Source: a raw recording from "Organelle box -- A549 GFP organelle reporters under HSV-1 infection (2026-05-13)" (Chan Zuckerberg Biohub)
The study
Live A549 human lung adenocarcinoma cells, each well carrying one of eight GFP organelle markers, are imaged uninfected or with mCherry-tagged herpes simplex virus 1 (HSV-1) at MOI 3. The collection allows organelles, cell shape, nuclei and viral signal to be followed together.

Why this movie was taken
It is one of 16 fields from infected well C5 of the RAB11A set; 9 fields from well D5 are the uninfected control. It was not chosen for what it shows and may be uneventful. Top left: GFP-tagged RAB11A (recycling endosomes), a maximum projection that may not span the whole cell depth. Top right: label-free phase, one plane. Bottom left: viral mCherry, which fills infected cells, one plane. Bottom right: Hoechst (DNA), one plane. Spinning-disk confocal, 0.352 µm per pixel. Eight frames, at 0, 3, 6, 9, 12, 15, 18 and 21 h after virus addition; cells can move, divide or detach unseen between frames. Fluorescence is reduced in size and shown at gamma 0.7 with fixed contrast; the brightest parts can saturate. Bleaching, drift and focus are uncorrected. Fields of one well may overlap and are not independent replicates.

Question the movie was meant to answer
Over 21 h after virus addition, do the RAB11A signal, cell shape, nuclei or viral mCherry change, and if so when and in which cells?

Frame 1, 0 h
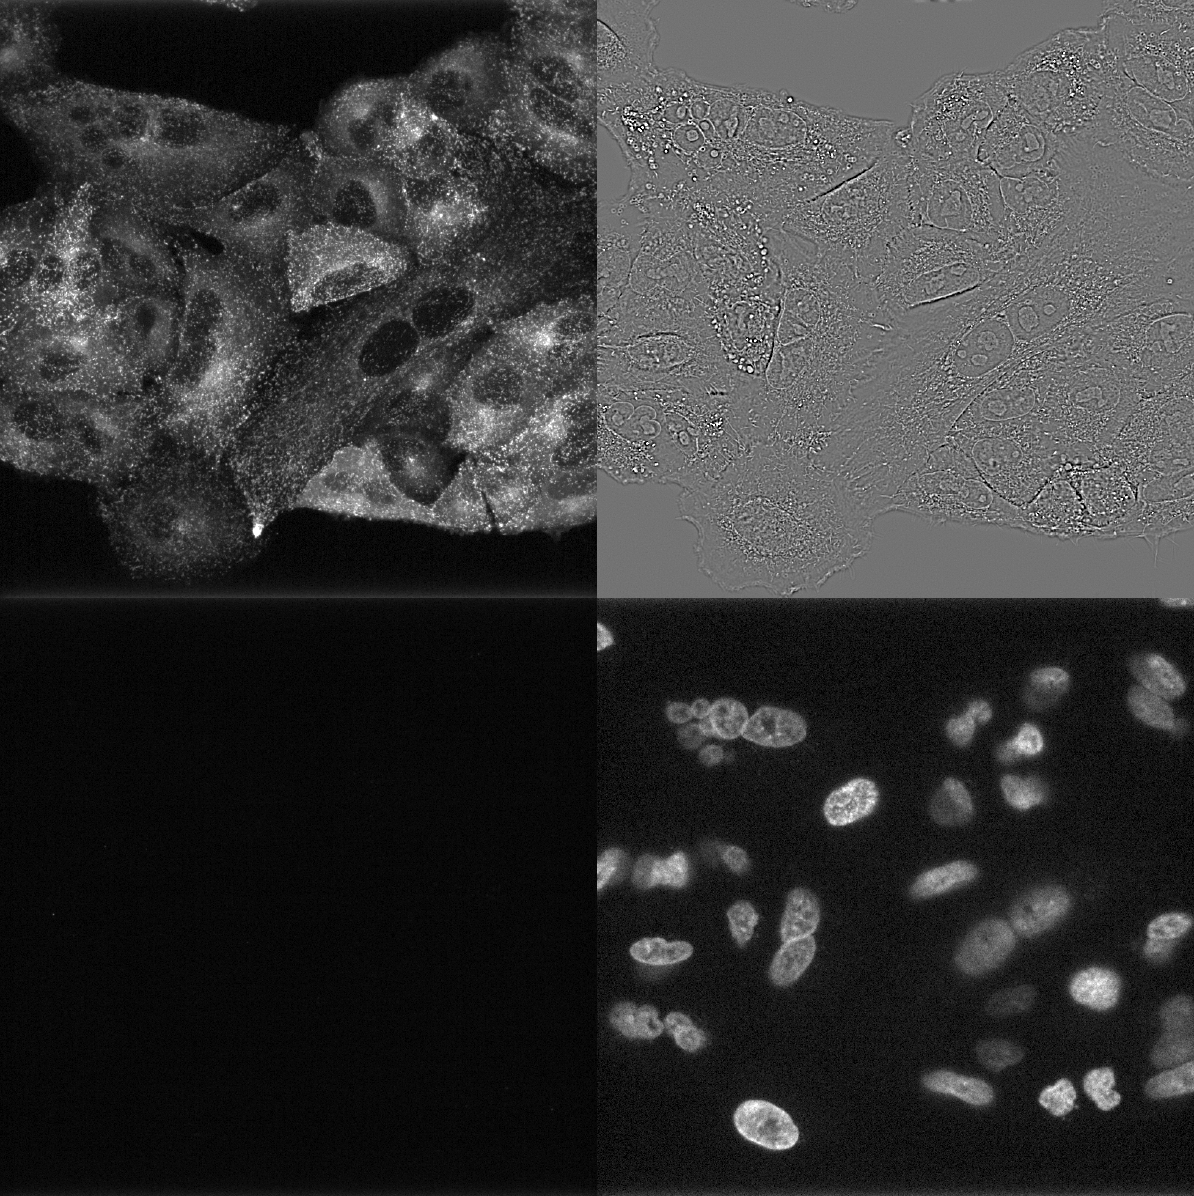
These A549 lung epithelial cells have only just met HSV-1 and form a mostly flat, joined island with free edges. Viral mCherry is essentially absent, as expected before the virus has entered, delivered its DNA to the nucleus and expressed its genes. The sheet is not wholly quiet: cells inside the island already carry beaded, bleb-like margins in phase, as some uninfected cells do.

RAB11A is a small GTPase that, in its GTP-bound form, recruits motors and tethers to recycling endosomes, returning internalised receptors and adhesion proteins to the plasma membrane. Here it marks scattered puncta throughout the cytoplasm, with brighter clusters beside many nuclei, probably the pericentriolar recycling compartment. Nuclei exclude it, and its level differs between neighbours, so each cell is best compared with itself.

Hoechst shows interphase nuclei with textured chromatin, and phase shows nucleoli in many. The population is already irregular: several nuclei are lobed, one large cell appears to hold two nuclei, and another carries a cluster of micronucleus-like bodies. Such shapes cannot later be credited to infection.

The experiment asks when each cell turns on viral expression, and whether RAB11A, nuclei and shape change with it. In other work HSV-1 remodels chromatin, rounds cells and takes its envelope from recycling endocytic membranes, a process in which RAB11 is implicated (PMC8262985).

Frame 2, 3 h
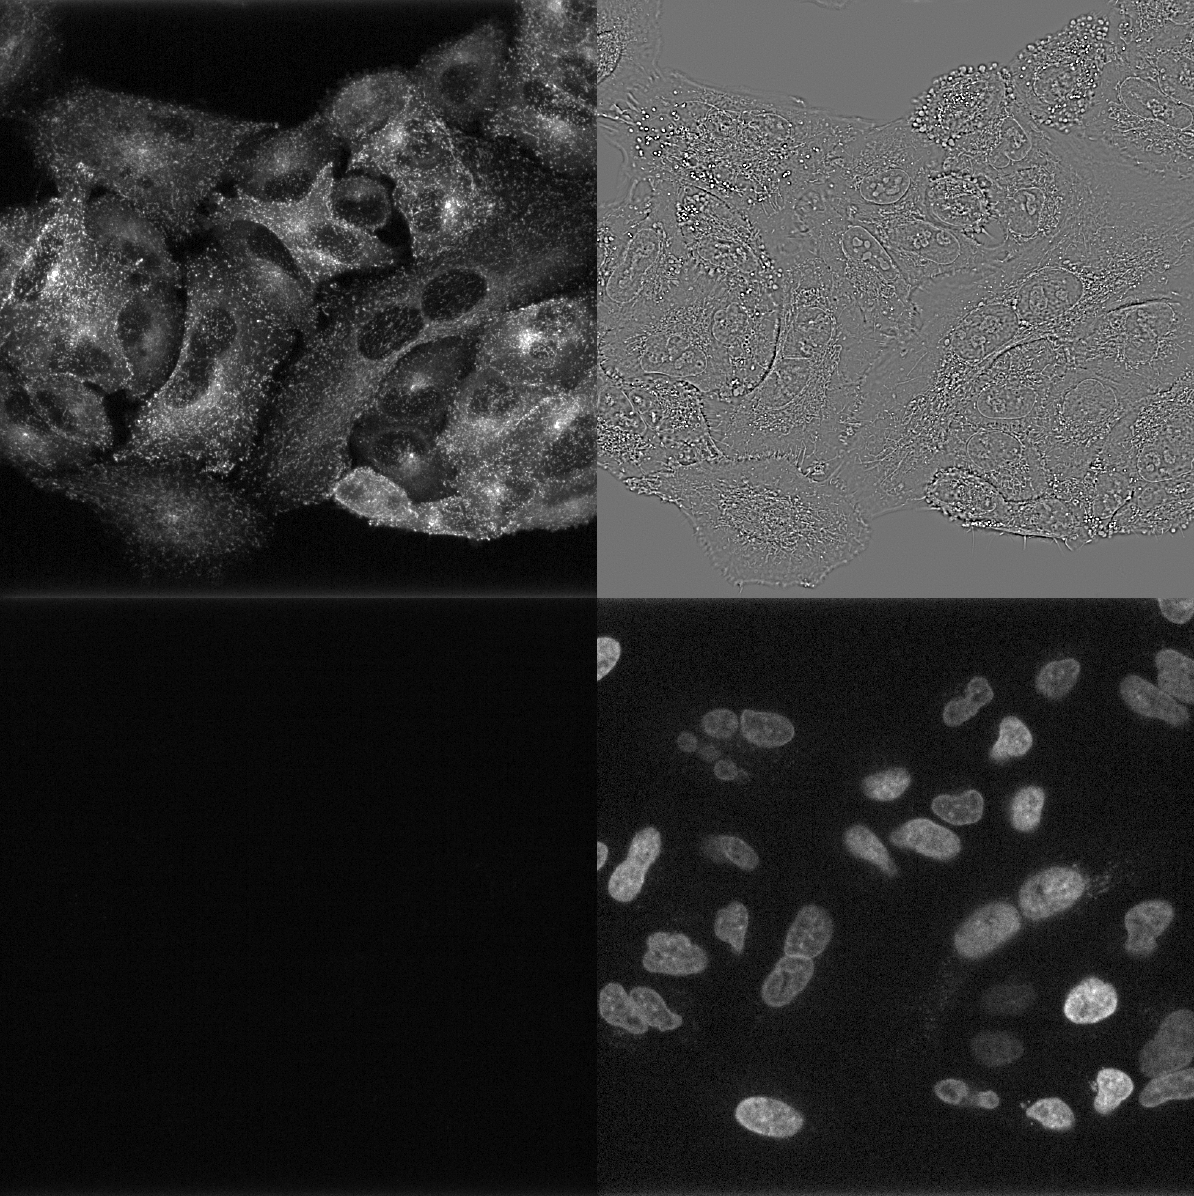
Infection is still invisible at 3 h: no cell shows viral mCherry above background. Entry and immediate-early transcription can happen by now in other HSV-1 infections, so the silence means only that reporter protein has not accumulated; it does not show which cells are infected.

The cells are nevertheless active. Several more, mostly along the upper edge and inside the island, have drawn in and carry beaded, bleb-like margins in phase, probably from actomyosin contraction. Many viruses provoke such contraction early (PMC5425256), but blebbed cells were already present at 0 h and also occur in the uninfected well, and the sheet as a whole has barely lost ground. This could be an early response to virus or ordinary motility and handling.

RAB11A is little changed: puncta persist in the periphery and juxtanuclear foci are about as numerous as at 0 h, so recycling endosomes have not yet been visibly redistributed.

The brightly stained, coarse-textured nucleus at the island's centre has been replaced by two smaller nuclei in adjacent, RAB11A-dim cells. They carry equal amounts of Hoechst signal, so the cell probably divided unseen, and early exposure to virus did not stop it. Elsewhere nuclei look smoother, but a focus change makes chromatin remodelling unsafe to infer.

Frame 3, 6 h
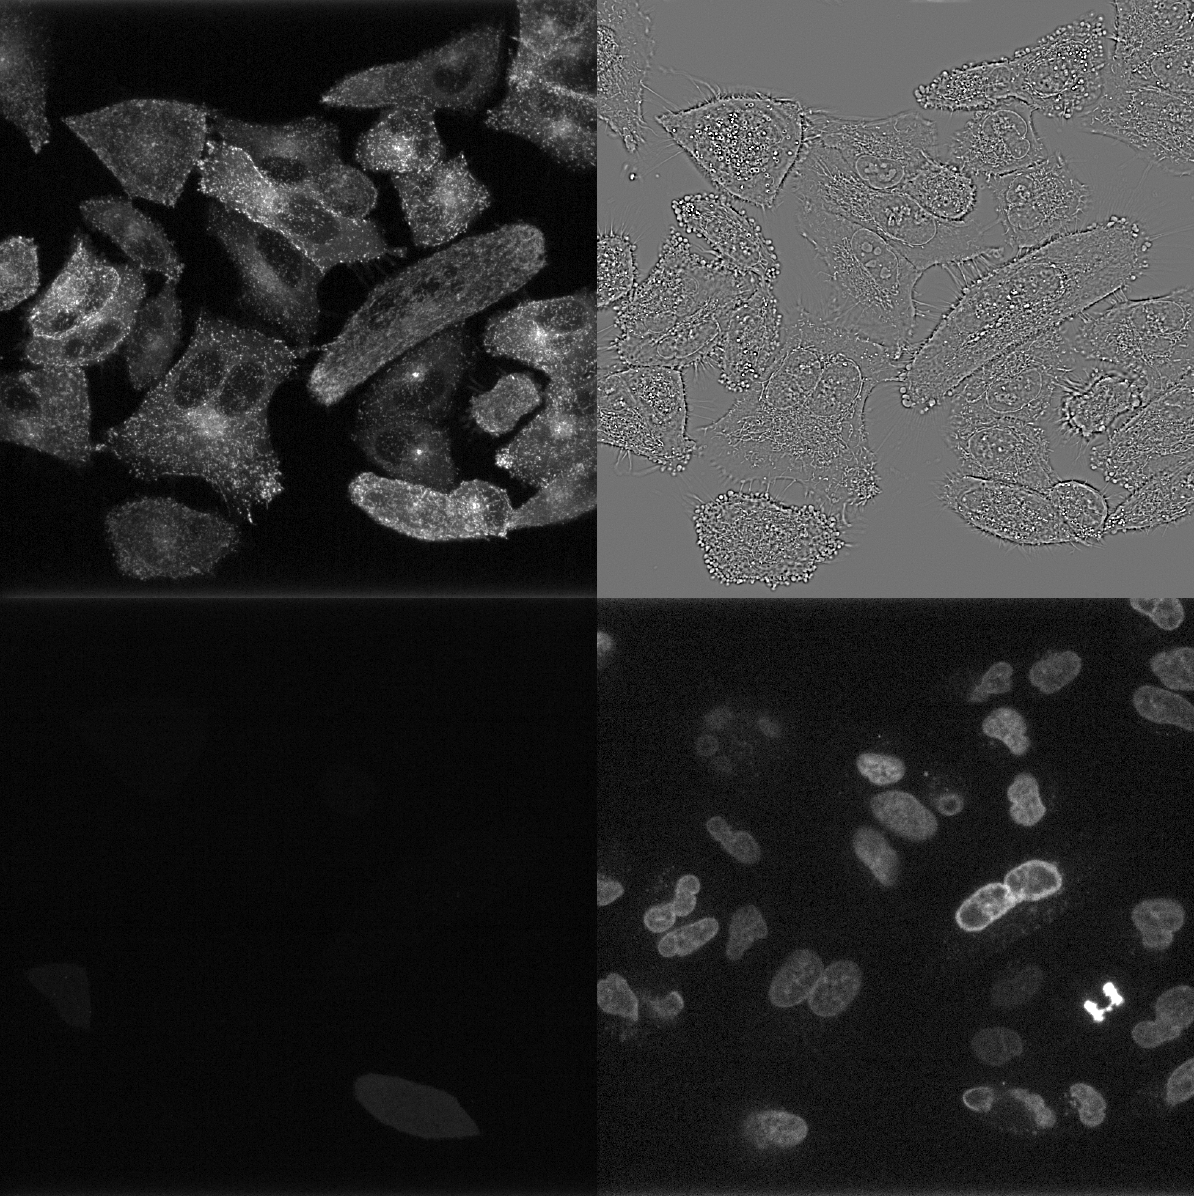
Viral gene expression has become detectable by 6 h. Faint mCherry fills one spindle-shaped cell at the lower edge of the island and, more weakly, an angular cell at its left edge. Signal is barely visible in the micronucleated cell and in a small, rounded, blebbing cell inside the island.

The sheet is also coming apart. Broad cells have shrunk into compact, bleb-edged bodies, leaving gaps and retraction fibres, and the cells cover about 57% of the field against 73% at 3 h. Uninfected fields hold or extend their cover over the same hours, so the contraction probably belongs to infection. Most retracted cells lack clear mCherry, so HSV-1 may act before reporter accumulates, although a well-wide stress is not excluded.

The large binucleate cell has narrowed into a slab. Its mCherry is at the limit of detection, yet its touching nuclei have developed bright Hoechst rims, about twice as bright as the centre in one of them. This is consistent with chromatin margination, which in other work accompanies growing HSV-1 replication compartments (PMC6832731).

A small, ragged cell is in late anaphase: two compact, intensely stained chromosome masses are separating, joined by a thin bridge of lagging DNA. Division therefore still proceeds in a cell without detectable reporter.

RAB11A puncta crowd as cells shrink. The two dim, mCherry-negative cells keep sharp juxtanuclear foci, so clustering does not track detectable viral expression.

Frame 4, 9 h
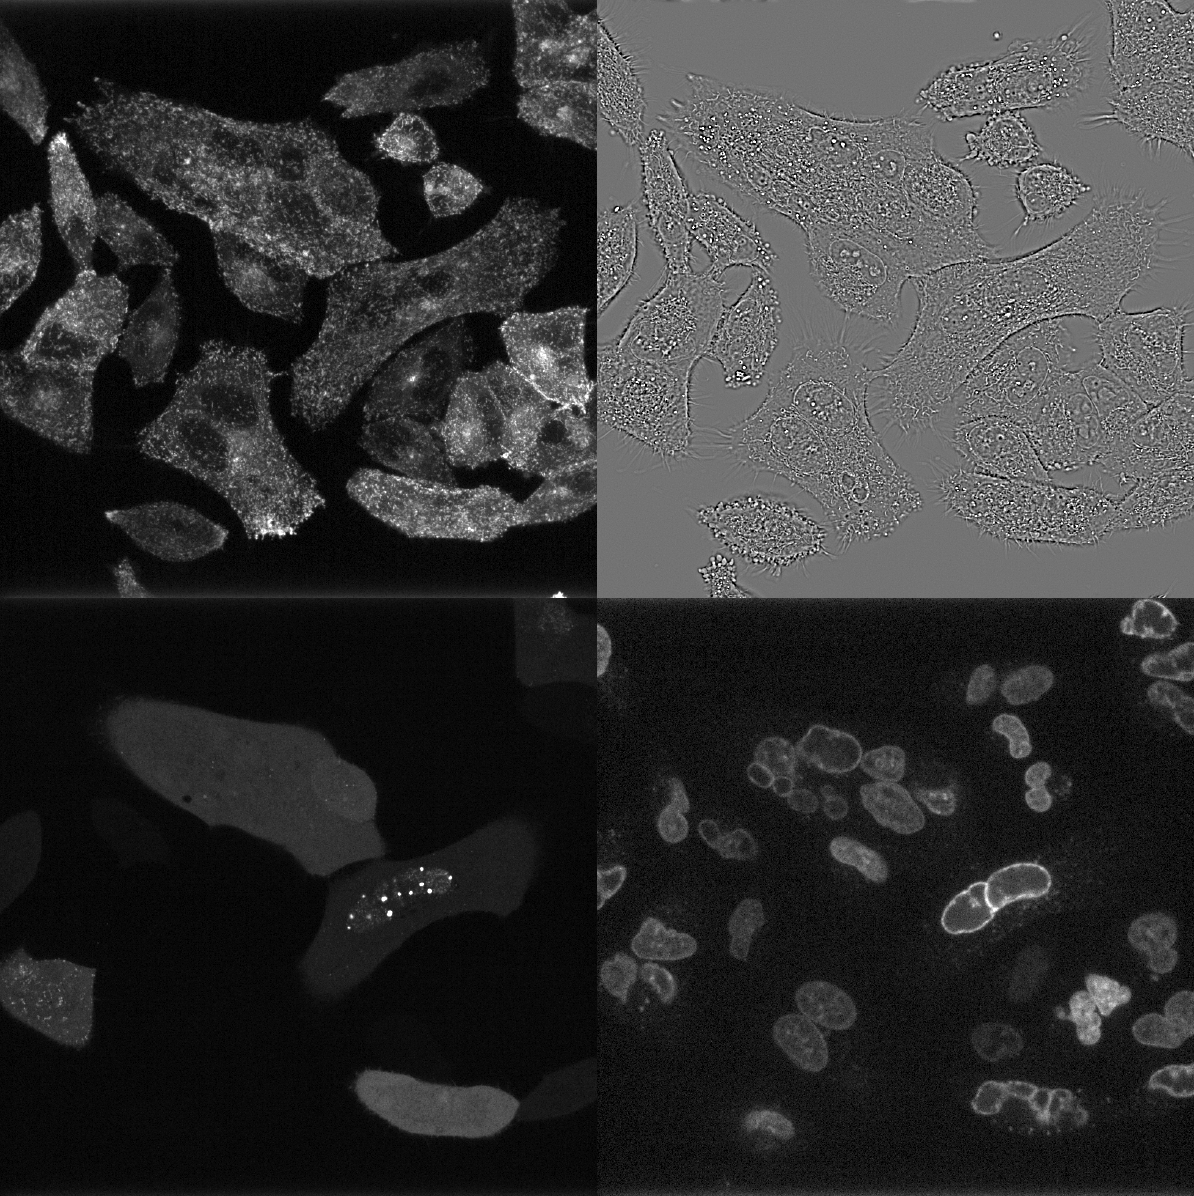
Viral expression has risen sharply by 9 h, and infected cells are probably fusing. Several cells with distinct borders and RAB11A levels at 6 h, including the micronucleated one, now form one mCherry-filled body with many nuclei and evenly scattered RAB11A puncta. Fusion is still incomplete: the small rounded cell that was already faintly positive at 6 h lies against this body, brighter than it and sharply outlined. The spindle cell likewise seems to have absorbed its rounded neighbour. HSV-1 glycoproteins drive such fusion in other work (PMC8472851), and mixing cytoplasm could spread mCherry without separate infections.

The large binucleate cell gains mCherry, including bright foci in its nuclei, while Hoechst retreats to thin rims about three times as bright as the centres, beyond anything seen in the uninfected nuclei examined. This strengthens the case for replication compartments displacing chromatin; the foci may be viral assembly sites or reporter aggregates. Yet this cell has respread, so contraction is reversible and infection does not simply round cells.

The cell in anaphase at 6 h has finished dividing: two mCherry-negative cells with bright, lobed nuclei now occupy its place. Other mCherry-negative cells have shrunk further, so retraction still does not track detectable reporter.

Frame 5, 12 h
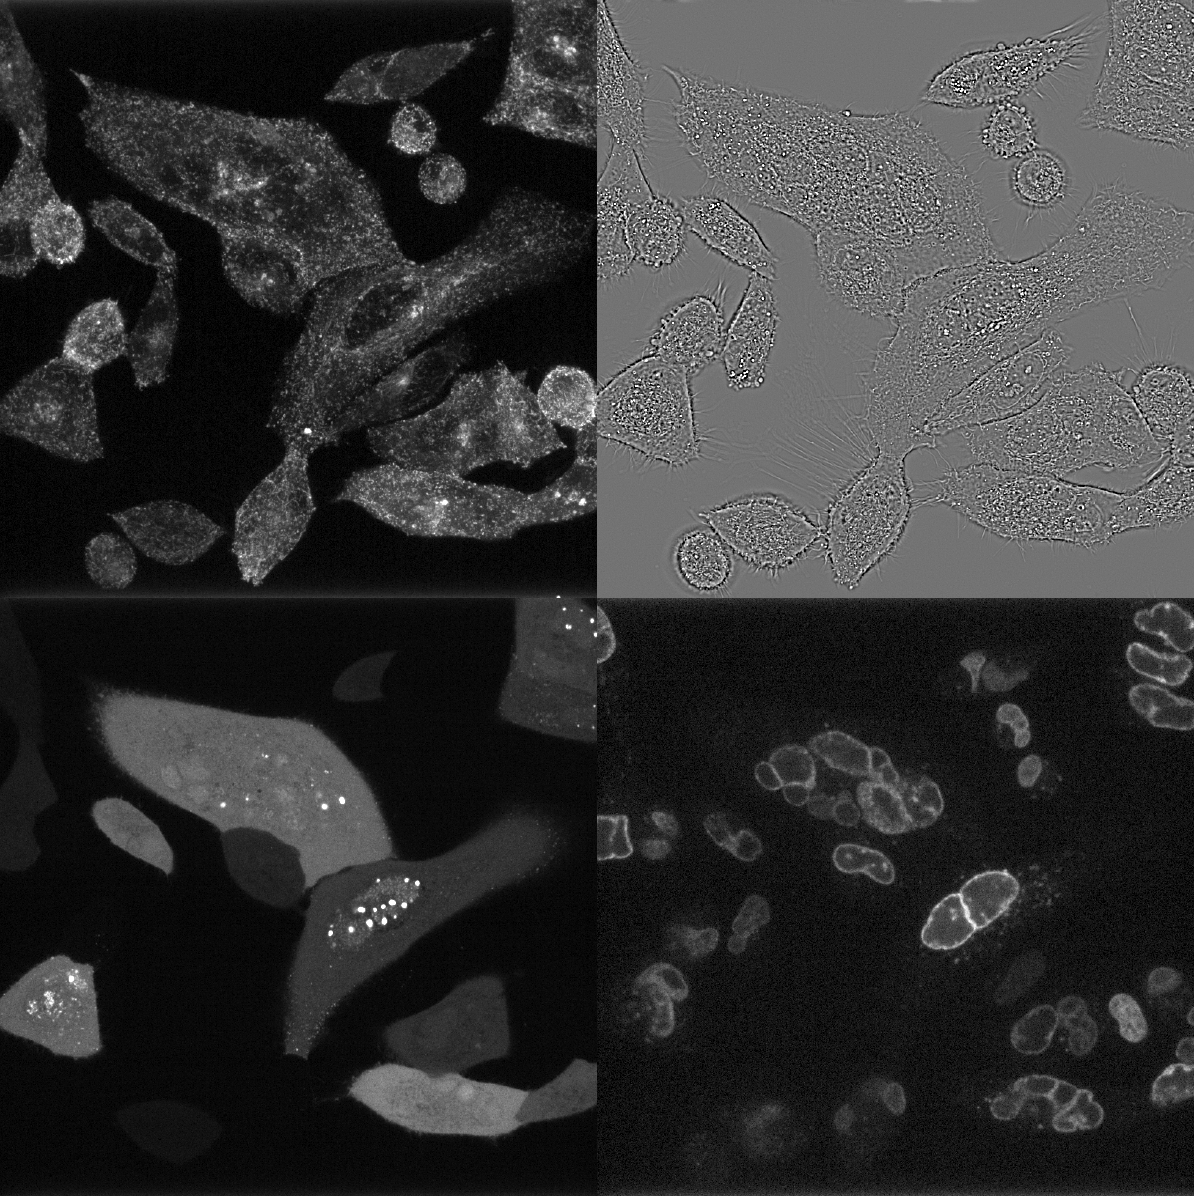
Viral expression is deepening in the first infected cells and starting in new ones, some still separate. The syncytium has now taken in the rounded cell that was outlined against it at 9 h: that border has gone and mCherry is even across the site. The spindle body has also brightened. mCherry ends sharply at dimmer neighbours beside each, so their cytoplasms have not mixed. A new multinucleate body among the crowded cells at lower right carries faint mCherry, probably a fresh fusion between a RAB11A-dim cell, just turning positive at 9 h, and a brighter neighbour.

Bright mCherry foci overlie nuclei in the syncytium, the upper-right body and the angular cell at the left as well as the binucleate cell, while Hoechst thins to nuclear rims. This fits expanding replication compartments, though reporter aggregation remains possible.

RAB11A has regathered near the syncytium's grouped nuclei and into a central cluster in the spindle body; the spindle's dimmer neighbour holds a few large puncta. In the binucleate cell short streaks of RAB11A run along the nuclei. Pooled centrosomes or altered recycling could explain the regathering; projection depth may contribute.

Contraction still occurs without detectable reporter: the broad mCherry-negative cell with two nuclei has collapsed into a spindle, leaving long retraction fibres, and several other negative cells have rounded. The uninfected sheet keeps spreading meanwhile, so early infection or signals from infected neighbours are likelier causes than routine culture stress.

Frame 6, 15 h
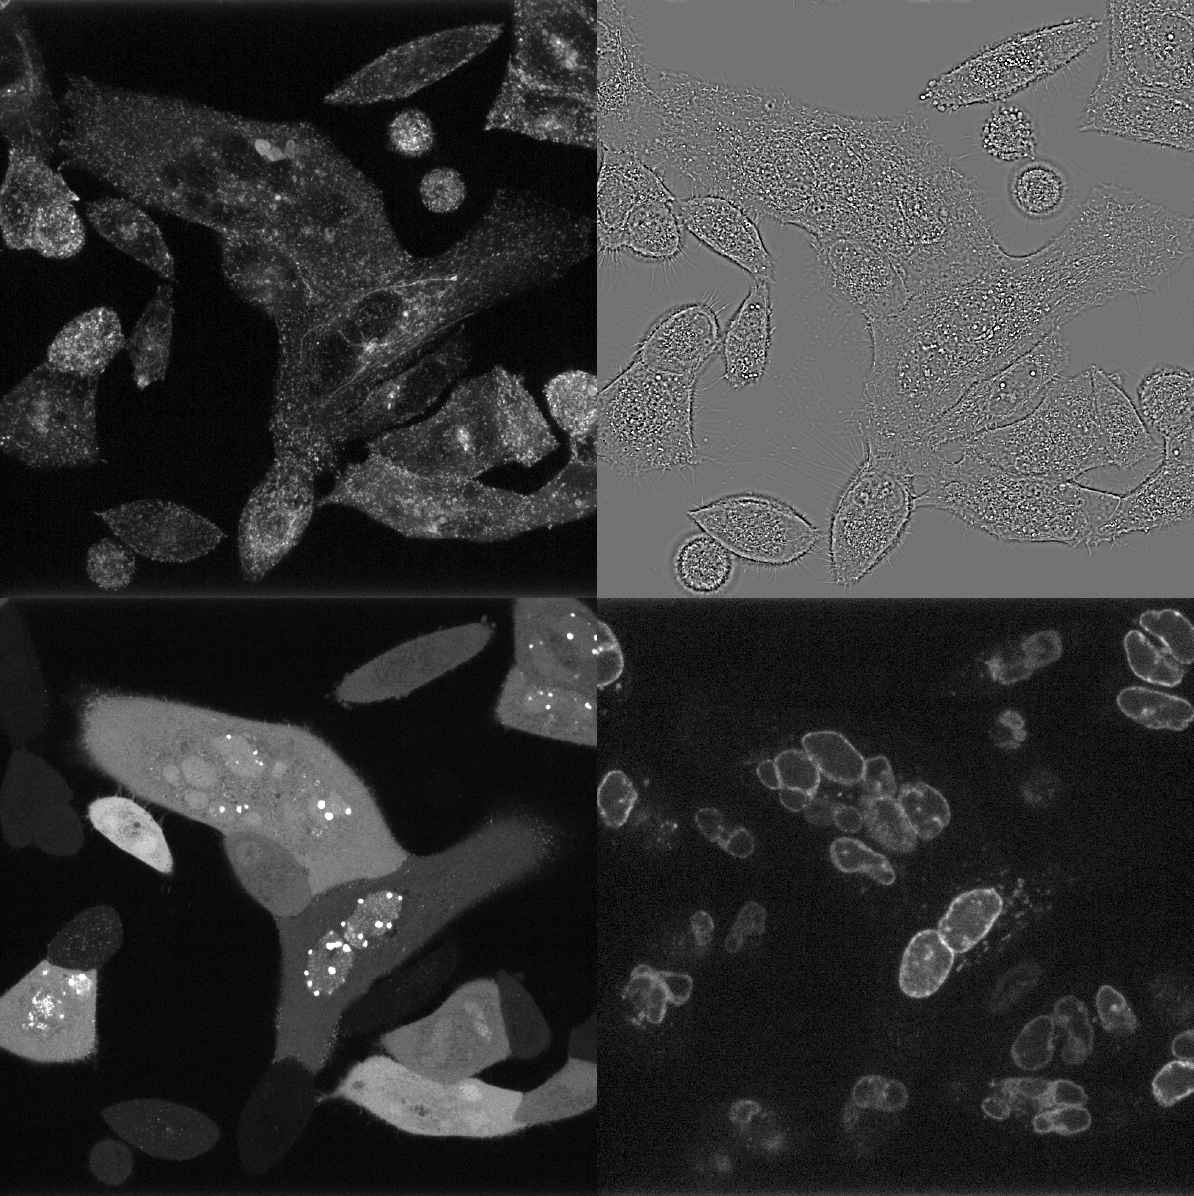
Viral expression now reaches most cells. The collapsed, fibre-trailing spindle and several compact cells that lacked clear mCherry at 12 h now carry faint signal, so at least some contracted before reporter became detectable. This favours early infection as one cause, although secondary infection remains possible. The two rounded cells near the upper spindle remain at or close to background.

Fusion probably continues: mCherry filled only one end of the upper spindle at 12 h and now fills all of it, around two nuclei, and the RAB11A-lined border that crossed it has gone. The sharp border between the syncytium and its brightening neighbour shows that contact and expression alone do not guarantee fusion.

The syncytium's nuclei now outshine its cytoplasm in mCherry, by roughly 30% where measured, and carry more foci, consistent with advancing nuclear replication or assembly. The binucleate cell stays dimmer in its cytoplasm while its nuclear foci enlarge.

RAB11A has largely lost its central cluster in the syncytium, leaving dimmer scatter and a few smooth, bright rounded bodies packed together, perhaps swollen endosomes. In the binucleate cell the streaks lengthen into lines, perhaps tubular endosomes or folded membrane. The syncytium loses about a sixth of its RAB11A signal in this interval while uninfected cells lose almost none, so bleaching is not the main cause, but flattening or focus may contribute.

